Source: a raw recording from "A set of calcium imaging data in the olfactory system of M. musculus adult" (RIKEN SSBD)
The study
In vivo two-photon GCaMP imaging of olfactory sensory neurons, their axon terminals in glomeruli, and mitral/tufted cells, comparing activity during nasal airflow and during odors at several dilutions.

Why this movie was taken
It is one of a series pairing periodic with continuous airflow across odor dilutions; this is the periodic case, not selected for what it shows. Filmed: olfactory bulb mitral/tufted cells (dendrites in glomeruli, inferred), GCaMP variant not recorded. Odor: amyl acetate 1:100000; one artificial sniff per 0.6 s (both inferred from labels). Odor onset about 48 s, first of six presentations, is inferred; offset and sniff times are not given. Both panels show the same 509 x 24 µm strip, 0.66 µm per displayed pixel. Top: fluorescence (gray). Bottom: dF/F against the 41-46 s mean: black no change, red +30%, yellow +80%, white +150% or more, blue -25%, cyan -50%. 188 frames, 0.106 s apart, each the mean of 3 scans (about six frames per sniff), from 41.0 to 60.8 s of a 315 s recording. Blurred; no motion or bleaching correction, so movement or focus drift can mimic signal.

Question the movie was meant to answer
Does mitral/tufted fluorescence change with pulsed airflow or with this dilute odor, and if so where and when?

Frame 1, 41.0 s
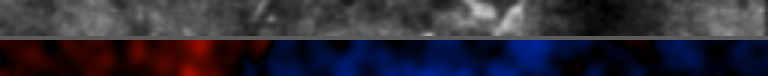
Mitral and tufted cells, the output neurons of the olfactory bulb, each send an apical dendrite into a glomerulus, where its tuft receives glutamate from sensory axons that share one odorant receptor. Depolarization and spiking admit calcium, so GCaMP brightens, while periglomerular and other inhibitory interneurons can hold the tuft down. In other work, sensory neurons are thought to respond to nasal pressure changes as well as to odorants [PMC8007577], so each artificial sniff could drive the bulb without odor. The experiment asks whether pulses every 0.6 s do this here, and what dilute amyl acetate adds from about 48 s.

Before odor, the tissue is already uneven in activity: the neuropil over roughly the first third of the strip sits about 5-10% above its own baseline, near +20% at one spot, while most of the remainder, including the brightest branched processes, lies slightly below. Those processes are probably dendrites, and the dark gap beside them may be a blood vessel or a space between glomeruli. Such a regional split could reflect glomeruli at different phases of sniff-driven or spontaneous activity. One frame cannot separate that from tissue movement or focus drift; a rhythm repeating about every six frames would favor airflow.

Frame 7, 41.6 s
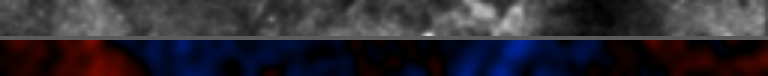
The mitral and tufted tufts go through roughly one rise and fall of calcium in about the time of one artificial sniff, with different regions peaking at different moments. The early-active first third relaxes as the signal spreads over most of the strip. The branched processes and adjoining neuropil then peak at about +15%, locally +20%, at 41.2-41.3 s, while the far end is already falling. By 41.5 s nearly everything beyond the first fifth is below baseline, and the near end is recovering; by 41.6 s the far end has rebounded too, while the branched processes remain low.

The regional split noted at 41.0 s therefore looks like a difference in timing rather than in steady activity. Such delays could come from glomerulus-specific sensory drive and inhibition. The processes hold their position, which argues against sideways movement, but pulse-linked focus shifts could still contribute. One cycle fits airflow drive; it does not yet establish a rhythm.

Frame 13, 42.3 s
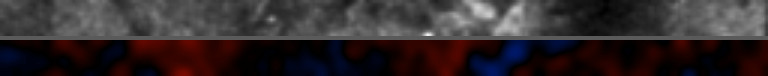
The mitral and tufted tufts go through a second cycle of calcium rise and fall, which strengthens the case for entrainment to airflow, since odor is still several seconds away. The far end peaks at about 41.7 s and the branched processes near 41.8 s, roughly 0.6 s after their previous peak. Most of the strip is then below baseline by 42.1 s, and the far end recovers at 42.3 s while the processes still lag.

One patch about 65 µm wide, a fifth to a third of the way along, runs nearly opposite: it stays low while the rest rises, then brightens at 42.2 s within fairly sharp borders. It is probably a glomerulus with different sniff timing, through later sensory input or periglomerular inhibition. Dips below a baseline averaged over many sniffs need not mean inhibition. A uniform focus shift would not explain the opposite phase, but tilting tissue might, and even the dark gap dims with its neighbors.

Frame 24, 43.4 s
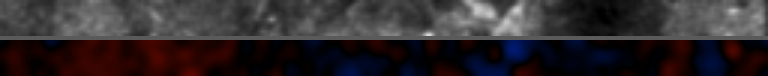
The mitral and tufted tufts continue cycling before odor. The branched processes and adjoining neuropil peak near 42.5 s and again near 43.0 s, about a sniff apart as before, with a trough between them at 42.7 s. This supports pacing by airflow, and the same field under continuous airflow lacks this 0.6 s rhythm.

The probable glomerulus in the first third now gives its strongest transient. It is low at 42.5 s and near baseline at 43.0 s, then reaches about +20% on average and +40% at its brightest at 43.2 s, confined within the borders it had earlier, while the processes and far end fall below baseline. By 43.4 s it has mostly relaxed. A local burst exciting many tufts could fill one glomerulus like this. Under continuous airflow the same patch also bursts by itself at irregular intervals, so this burst is probably spontaneous rather than an answer to one pulse.

Caution is needed: the trough spreads through even the dark gap, and both falls take about 0.2 s, faster than many GCaMPs clear. Focus movement could contribute, although the patch's sharp borders argue against a uniform shift.

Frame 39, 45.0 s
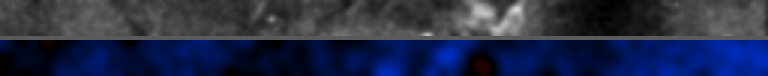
Airflow-paced cycling of the mitral and tufted tufts continues before odor. Tissue beyond the first third rises at about 43.7, 44.2 and 44.8 s, with troughs at 43.9, 44.5 and 45.0 s, close to the sniff period. Size and place vary: the far end is strongest at 44.2 s, at about +15%, locally +20%, whereas at 44.8 s the neuropil beside the branched processes is strongest, at only about +7%.

The first third counters the rest at 43.8 and 44.5 s, across the same sharp border. The out-of-phase territory is therefore broader than the 65 µm patch I described, nearer 160 µm, and may hold more than one glomerulus. A fixed border suggests separate sensory input or local inhibition on each side.

By 45.0 s almost the whole strip is low, so the opposition is not strict. The dark gap also rises and falls with its neighbors, so stray out-of-focus light or pulse-linked tissue movement probably adds to the calcium signal.

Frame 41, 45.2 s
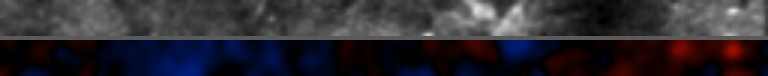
The mitral and tufted tufts leave their trough and begin another airflow-paced rise, still without odor. Calcium signal bottoms out at 45.1 s, most deeply around the branched processes. By 45.2 s the far end leads, averaging only about +6% but reaching about +20% in two compact spots, while the neuropil beside the processes is only back near baseline. The far end was also early at 41.7 s, so its tufts may receive earlier sniff-driven input on some sniffs.

Tissue from about an eighth to two-fifths of the way along stays low, again out of step. This time it extends past the border at one third, so that border is less fixed than I suggested.

The processes show a small gain on one arm beside a loss on the other, but sideways they shift by only a fraction of a micrometer, so slightly different calcium timing in the arms or a focus change is likelier than sliding tissue. One of the far-end spots also lit briefly at 43.4-43.6 s and not on most sniffs, which suits a small dendrite or cell body firing now and then better than a focus shift repeated with every pulse.

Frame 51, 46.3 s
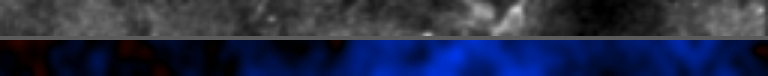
The mitral and tufted tufts complete two more cycles of calcium rise and fall before odor, still paced near the sniff period. Tissue beyond the first third is high at 45.4 s, at roughly +10%, locally +20%, around the branched processes and far end, and more weakly so at 46.0-46.1 s. It falls low at 45.7 s and again at 46.3 s.

The first cycle refines the "opposition" I described: activity looks shifted in time rather than reversed. The far end leads at 45.2 s and the middle joins by 45.4 s. Tissue a sixth to a third of the way along rises weakly at 45.6 s, and the near end only at 45.8-45.9 s, when the rest is low; that peak is 0.4 s late for this cycle or 0.1-0.2 s early for the next. Glomeruli with different sniff phases could produce this order, as in other work, where tufted and mitral cells also prefer different phases [PMC7378796]; tissue tilting with each pulse could too.

The brightest far-end spot fades over about 0.3 s as the region brightens broadly, which resembles a calcium transient as much as a focus change. The dark gap still cycles too.

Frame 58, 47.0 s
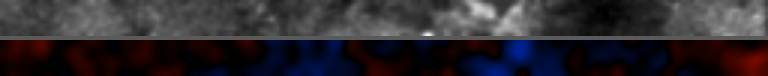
The mitral and tufted tufts complete another airflow-paced cycle before odor, with trough to trough and far-end onset to onset both taking about 0.6 s. After the 46.3 s trough, the extreme far end leads at 46.4 s, locally at about +20%, and the rest beyond the first third joins weakly at 46.5 s, at about +5%. The far end relaxes by 46.7 s while part of the branched processes stays slightly up; all of that tissue is low at 46.8-46.9 s, and the far end leads again at 47.0 s.

The probable glomerulus in the first third brightens at 46.4 s, alongside the far end and before the middle, so the fixed order I proposed at 46.3 s does not hold for it. When the whole first third rises weakly at 46.9 s, it could be late for one sniff or early for the next. Sniff-to-sniff changes in local excitation or inhibition could shift its timing; so could variable tilting. The border near one third returns, but the dark gap still follows its neighbors, so movement or stray light remains possible.

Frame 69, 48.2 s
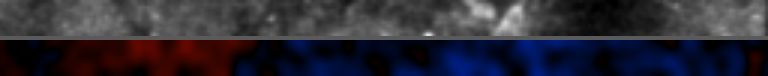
The mitral and tufted tufts stay paced by airflow as the inferred odor onset passes, with no clear odor response yet. Tissue around the branched processes peaks at about +10%, locally +15-20%, at 47.2 and 47.8 s, one sniff apart. The first third is weakly high, at about +5-10%, at 47.6 and 48.2 s, while most of the rest is low, so its timing, roughly 0.4 s after one peak and 0.2 s before the next, now holds for two sniffs. Its 48.2 s rise therefore needs no odor to explain it.

Within the first third, the patch nearest the border brightens at 47.5 s, before the near end joins at 47.6 s. This supports more than one glomerulus with separate timing. The far end stays near baseline at 47.8 s and falls by 48.0 s, so its usual lead is not obligatory; its sniff-driven input may vary, or local inhibition may cut it short. The dark gap follows its neighbors less closely at 47.8 s, but still dims in the troughs, so movement remains possible.

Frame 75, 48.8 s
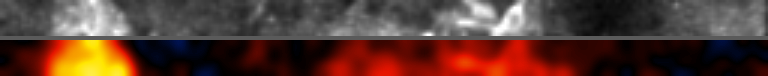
Some mitral and tufted tufts now respond far more strongly than to airflow alone, probably to amyl acetate, about 0.7 s after its inferred onset. Airflow first drives a weak rise beyond the first third at 48.3-48.4 s, then a trough. During that trough, one domain near the near end, about 50 µm wide and probably a single glomerulus, rises from near baseline at 48.6 s to roughly +20% at 48.7 s and about +70% on average, +90-100% at its brightest, at 48.8 s, exceeding every pre-odor transient. Tufts there probably share strong input from odor-sensitive sensory axons, amplified by local excitation.

The middle neuropil and branched processes, still below baseline at 48.7 s, follow at 48.8 s, at about +15-25%, locally +40%, so their input may be weaker or slightly later. The far end and the patch that burst at 43.2 s stay near baseline. This selectivity and the domain's fixed borders make movement an unlikely main cause.

The domain fires 0.6 s after its 48.2 s rise, so odor may be boosting its usual sniff phase.

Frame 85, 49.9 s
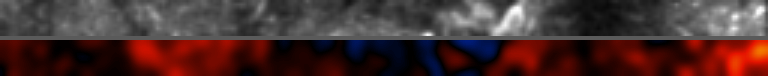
The mitral and tufted tufts now fire two strong calcium bursts about a sniff apart, and glomeruli differ in how well they sustain them. The strongly responding domain near the near end peaks at roughly +100% at 49.0 s, falls to about +20% by 49.4 s, regains only about +35-40% at 49.6 s, and is near baseline by 49.9 s. Growing periglomerular inhibition, presynaptic suppression or sensory adaptation could weaken its second burst. Under continuous airflow this domain and the far end also answer with paired bursts, smaller at first, so the pairing need not come from odor-laden sniffs.

The far end was late, not unresponsive as I implied at 48.8 s: it rises about 0.15 s after the domain, averages about +55% and reaches +80-90% locally at 49.2 s, and nearly repeats this at 49.7 s, with its bright structures holding their places. The branched processes also repeat, at about +35-50%. The far end now trails the middle by about 0.1 s instead of slightly leading, probably through glomerulus-specific odor latency.

The neighboring patch from 43.2 s stays near baseline at both burst peaks and rises to only about +15-20% in the troughs at 49.4 and 49.9 s. The dark gap reaches about +20% in both bursts, so it collects light from its active neighbors.

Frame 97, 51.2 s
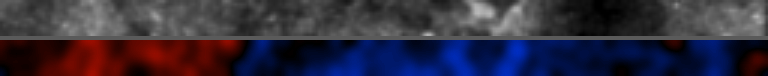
The odor-driven bursts in the mitral and tufted tufts have stopped, leaving a weak rhythm near the sniff period. The far end's second burst is already fading at 49.9 s, with its brightest spots near +50%, and reaches baseline by 50.3 s as its bright structures dim in place. No third burst follows: the domain that fired first is below baseline at 50.1-50.3 s, when its next would be due, and the middle manages only about +10% at 50.1-50.2 s and less at 50.7 s.

Odor has probably cleared, because the response under continuous airflow also ends by about 50.3 s across most of this field; adaptation or growing inhibition in the tufts could still have hastened it. The first domain's dip resembles its pre-odor opposition to the rest, so it need not be odor-evoked inhibition.

By 51.2 s the first third is at roughly +10%, locally +20%, while most of the rest is low, restoring the earlier split. The far end barely recovers at 50.7 s, so its usual lead has not returned. The dark gap dims at 50.5 s along with its neighbors, so stray light or movement may deepen that trough.

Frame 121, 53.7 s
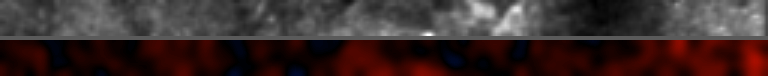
The mitral and tufted tufts return to their weak fluctuation, with no further odor burst evident. The far end averages about +15% at 51.9 s, locally +30%, and about +10% at 53.7 s, so whatever ended its bursts did not leave it lastingly suppressed. The domain that first answered the odor peaks once per sniff, at 51.2, 51.8, 52.4, 53.0 and 53.6 s, each time 0.1-0.2 s before the middle. Its peaks of about +13-16% at first exceed its pre-odor ones and then shrink to +7-9%, perhaps lingering excitability, release from inhibition or a trace of odor.

The probable glomerulus beside it opposes the rest at 52.9 s, but nearly the whole strip is low at 51.6 s and weakly raised at 53.7 s, so coupling across the field remains loose.

A small bright structure in the first third shows up at 51.2 and 52.9 s, when this neighboring glomerulus is active; it does the same in bursts under continuous airflow, so it is probably a dendrite or cell body rather than a focus effect. The dark gap rises at 52.0 s in much the proportion it did during odor, as scattered light from active neighbors would.

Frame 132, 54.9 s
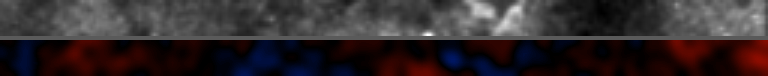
The mitral and tufted tufts are again cycling with airflow, through two closely matching rounds and with no renewed odor burst. The far end rises at 53.7, 54.3 and 54.9 s, one sniff apart, averaging only about +5-10%, locally +20-25%. Neuropil in the middle and one arm of the branched processes are relatively high at 53.9 and 54.4 s, as the far end relaxes, and nearly everything beyond the first third is low at 54.1 and 54.7 s. The far end's small lead, 0.1 s or less, which I said at 51.2 s had not returned, is therefore back, so odor probably changed the timing only temporarily.

Within the first third, the domain that first answered the odor stays regular, peaking at 54.2 and 54.8 s at about +7-10%, ahead of the middle. The neighboring glomerulus is less so, reaching about +7% at 54.1 s but only +2% at 54.8 s. Variable sensory drive or local inhibition could explain this.

The dark gap dims in both troughs, and the bright arm's outline changes slightly with the cycle, so pulse-linked refocusing may exaggerate the rhythm.

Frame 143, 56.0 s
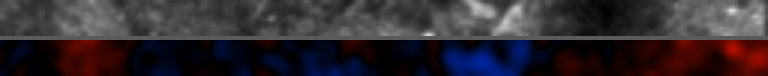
The mitral and tufted tufts keep cycling with airflow without a renewed odor burst, but how strongly each region joins varies between sniffs. Troughs beyond the first third at 55.3 and 55.8 s follow the one at 54.7 s by about a sniff each. The far end stays high to 55.1 s, at about +7%, locally +20-30%, contributes only weakly at 55.6 s when the middle and one arm of the branched processes reach about +5-10%, then leads again at 56.0 s. Uneven sensory drive or local inhibition could produce such weak turns.

The domain that first answered the odor peaks at 54.8 and 56.0 s, at about +10%, and only weakly at 55.4 s, always about 0.2 s before the middle; it is low at 55.6 s because it falls as the middle peaks. Its sniff phase is therefore steady, and what varies is the strength of its turn.

Nearly everything, including the dark gap, dims within 0.2 s by 55.3 s, so refocusing or stray light may still contribute. The compact far-end spot at 56.0 s is the one seen at 43.4 and 45.2 s. It misses most sniffs, so it is more likely a small structure firing intermittently.

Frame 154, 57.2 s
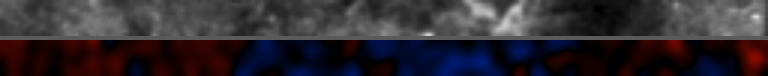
The mitral and tufted tufts go through two more airflow-paced cycles without a renewed odor burst. Activity passes from the far end at 56.0 s to the middle neuropil and one arm of the branched processes at 56.2 s, both about +5-10%, locally +15%. Nearly the whole strip is low at 56.5 s. In the next round, the far end rises only weakly and patchily at 56.7 s, the same arm peaks at about +13%, locally +20%, at 56.8 s, and most tissue is low again by 57.0 s.

The domain that first answered the odor rises at 56.0 s, weakly at 56.6-56.7 s and again at 57.2 s, when the middle is low. It leads the middle by 0.1-0.2 s and the far end by less, perhaps because its sensory input arrives earlier, although bowing or tilting tissue could produce the same order.

Two different small structures light in the far end, one at 56.0 s that fades over about 0.3 s and another about 16 µm farther along at 57.2 s. Separate dendrites or cell bodies firing on different sniffs would explain this better than one structure moving in and out of focus. The dark gap still dims in both troughs.

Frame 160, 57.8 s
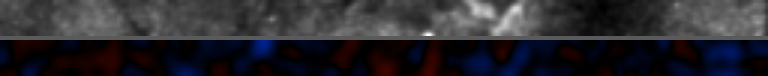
The mitral and tufted tufts complete another airflow-paced cycle, in a clearer sequence than before and without a renewed odor burst. The first third and the far end are already raised at 57.2 s. The middle neuropil and branched processes swing from low to raised by 57.3 s and peak at about +10%, locally +15-20%, at 57.4 s, one sniff after their 56.8 s peak. Signal then falls in the same order: the first third and far end are low by 57.5 s while parts of the middle stay up, and nearly the whole strip is low at 57.6 s.

The first third recovers weakly at 57.7 s, before the rest, which supports the lead I noted at 57.2 s. Its tufts may receive earlier sensory input or escape inhibition sooner. By 57.8 s most tissue is only back near baseline.

The dark gap rises and falls with the middle, so tilting or refocusing tissue could still produce part of this apparent sequence. The compact far-end structure lit at 57.2 s dims with its surroundings, which either calcium decay or refocusing would explain.

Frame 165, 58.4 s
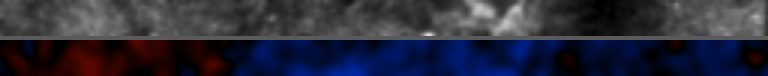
The mitral and tufted tufts complete another airflow-paced cycle without a renewed odor burst, but the far end does not lead this time. The middle neuropil and branched processes peak at about +5-10%, locally +15-20%, at 57.9-58.0 s, roughly one sniff after their 57.4 s peak, while the far end stays patchy and near baseline. Its airflow drive may have been weaker on this sniff, or inhibition stronger.

The first third is low by 58.0 s as the middle peaks, then recovers at 58.3 s from the near end inward. By 58.4 s it is at about +5%, locally +10%, across a sharp border from the low middle. This fits its usual place just ahead of the middle, although in a repeating rhythm an early start to one cycle cannot be told from a late response to the previous one.

One arm of the processes stays up to 58.2 s as its surroundings fall, perhaps from slower calcium clearance or a small shift. The dark gap still dims in the 58.3 s trough, so movement or stray light may contribute.

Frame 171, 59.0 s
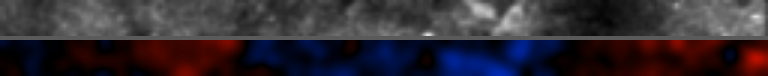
The mitral and tufted tufts run through another airflow-paced cycle with no renewed odor burst, and the probable glomerulus that burst at 43.2 s again separates from its neighbors. Tissue beyond the first third rises at 58.5 s. The middle neuropil and one arm of the branched processes peak at about +7% and +13%, locally +20%, at 58.6 s, roughly one sniff after their last peak, and nearly all of it is low by 58.8 s. The probable glomerulus then reaches about +12% at 58.9 s, within sharp borders, while the domain that first answered the odor stays near baseline. These two domains rose weakly together at 58.4 s, so they are probably separate glomeruli with loosely coupled input or inhibition.

The far end rises at 59.0 s, regaining its lead over the middle. Because the glomerulus peaks about half a sniff from the middle, early and late remain indistinguishable. A small bright structure within it brightens as it activates, as it did in earlier bursts, so it probably belongs to that glomerulus. Tissue flanking the dark gap dims at 58.8 s, and refocusing cannot be excluded there.

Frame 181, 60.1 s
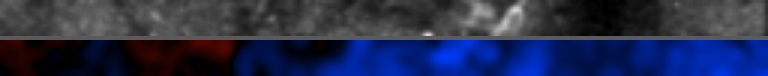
The mitral and tufted tufts pass through two more airflow-paced cycles without a renewed odor burst, and the far end again contributes unevenly. In the first, the far end is already up at 59.0 s and reaches about +10%, locally +30%, at 59.1 s. The middle and one arm of the branched processes join by 59.2 s, the arm at about +10%, and the middle fades first. In the next, the middle leads weakly at 59.7 s while the far end is weak and patchy, slipping to baseline or below by 59.8 s. Variable sensory drive or periglomerular inhibition could make it drop out this way.

Troughs at 59.5 and 60.1 s are about a sniff apart. The probable glomerulus from 43.2 s is up at 59.0 and weakly at 60.1 s but stays about 8% below baseline from 59.4 to 59.7 s, so it skips a sniff.

The 60.1 s trough is deepest along the processes and includes the dark gap, and the compact structure lit in the far end at 59.0-59.2 s fades. Lower calcium could do this, and refocusing may deepen it.

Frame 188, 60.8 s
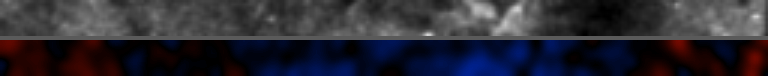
The mitral and tufted tufts end the movie in another airflow-paced cycle, without a renewed odor burst. The middle neuropil rises weakly at 60.3-60.4 s, to about +5%, one arm of the branched processes peaks at 60.5 s, also near +5% and locally +15%, and both are low by 60.7 s, one sniff after the last trough. The far end skips this rise, then leads again at 60.8 s.

Within the first third, the probable glomerulus from 43.2 s is up at 60.1 and 60.6 s, so the sniff it skipped at 59.5 s was not part of a regular alternation. Its neighbor, the domain that first answered the odor, follows about 0.1-0.2 s later each time, perhaps through later sensory input or inhibition. The extreme near end, quiet in most cycles, reaches about +9%, locally +20%, at 60.7 s.

The processes take on a similar outline at 60.2 and 60.8 s, so pulse-locked refocusing may contribute. The rhythm is absent under continuous airflow, so it follows the pulses, but whether calcium or movement carries more of it remains open; the larger, selective bursts at 48.7-50 s are the stronger evidence for neural activity.

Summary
Mitral and tufted cells receive glutamate from sensory axons in glomeruli, where interneurons restrain their apical tufts. Spiking and synaptic input admit calcium, which GCaMP reports. From 41.0 to about 48 s, before odor, the probable tufts rose and fell every 0.60 s, the inferred sniff period, mostly within ±15%. The domain that later answered the odor peaked about 0.15 s before the middle and branched processes on every sniff, and the far end led them slightly, by about 0.04 s on average. The patch next to that domain was only loosely timed; it burst alone at 43.2 s, to about +20%, locally +40%.

About 0.7 s after inferred odor onset, a domain about 50 µm wide near the near end rose to about +70% (48.8 s), peaking near +100% at 49.0 s. The branched processes joined at about +45%, and the far end about 0.15 s later, averaging +55% and locally +80-90% at 49.2 s. A second burst at 49.6-49.7 s was weaker in the first domain but nearly full at the far end. Signal was near baseline by 50.3 s. The weak rhythm continued to 60.8 s without another burst; the first domain's airflow peaks were briefly larger, at about +13-16%, from 51.2 to 52.4 s.

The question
Fluorescence does change with pulsed airflow. The 0.6 s rhythm has an amplitude of about 8-12% beyond the first third, before and after odor, and is absent from the same field under continuous airflow. How much is neural is unproven. Sideways movement is only a fraction of a micrometer, and the dark gap follows its neighbors in much the same proportion in the rhythm as in the odor bursts, as scattered light would. Neither rules out a focus shift with each pulse. In other work, glomerular inputs and many tufted cells lock to sniffs without added odor [PMC7378796].

The odor response is more convincing: 48.7-50 s, in the near-end domain, middle, branched processes and far end, while the 43.2 s patch stayed near baseline at the burst peaks. Its size, selectivity and fixed borders argue against movement as the main cause, and the same regions respond under continuous airflow, about 0.2 s later. Still, each is one presentation with an inferred onset, so amyl acetate and a valve artifact are not separated.

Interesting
1. Odor bursts faded unevenly: the first domain's second burst was about a third of its first, while the far end's was nearly unchanged. Continuous airflow shows a similar contrast, with a smaller first burst in the domain (about +35%) and paired bursts 0.6-0.7 s apart, so the pairing need not be sniff-driven. Glomeruli may differ in adaptation or inhibition. Confidence is moderate for the difference, low for the cause. Compare all six presentations, image sensory terminals simultaneously, and block GABA receptors locally.

2. The near-end domain preceded the far end by about 0.1 s during airflow and 0.15 s during odor, so that order did not reverse. What changed is that the far end moved from slightly ahead of the middle to about 0.1 s behind it. Relative timing could carry odor information. Confidence is low, because these shifts are about one frame and come from one onset. Align unaveraged scans to recorded sniff times across dilutions.

3. Neighboring domains in the first third differ in coupling: the odor-responsive one keeps a fixed sniff phase, while the patch beside it varies, skips sniffs and bursts alone, as it also does under continuous airflow. It may be driven mainly by spontaneous local excitation. Confidence is moderate for the difference, low for the cause. Co-image a calcium-insensitive fluorophore, stop the airflow, and occlude the nostril.

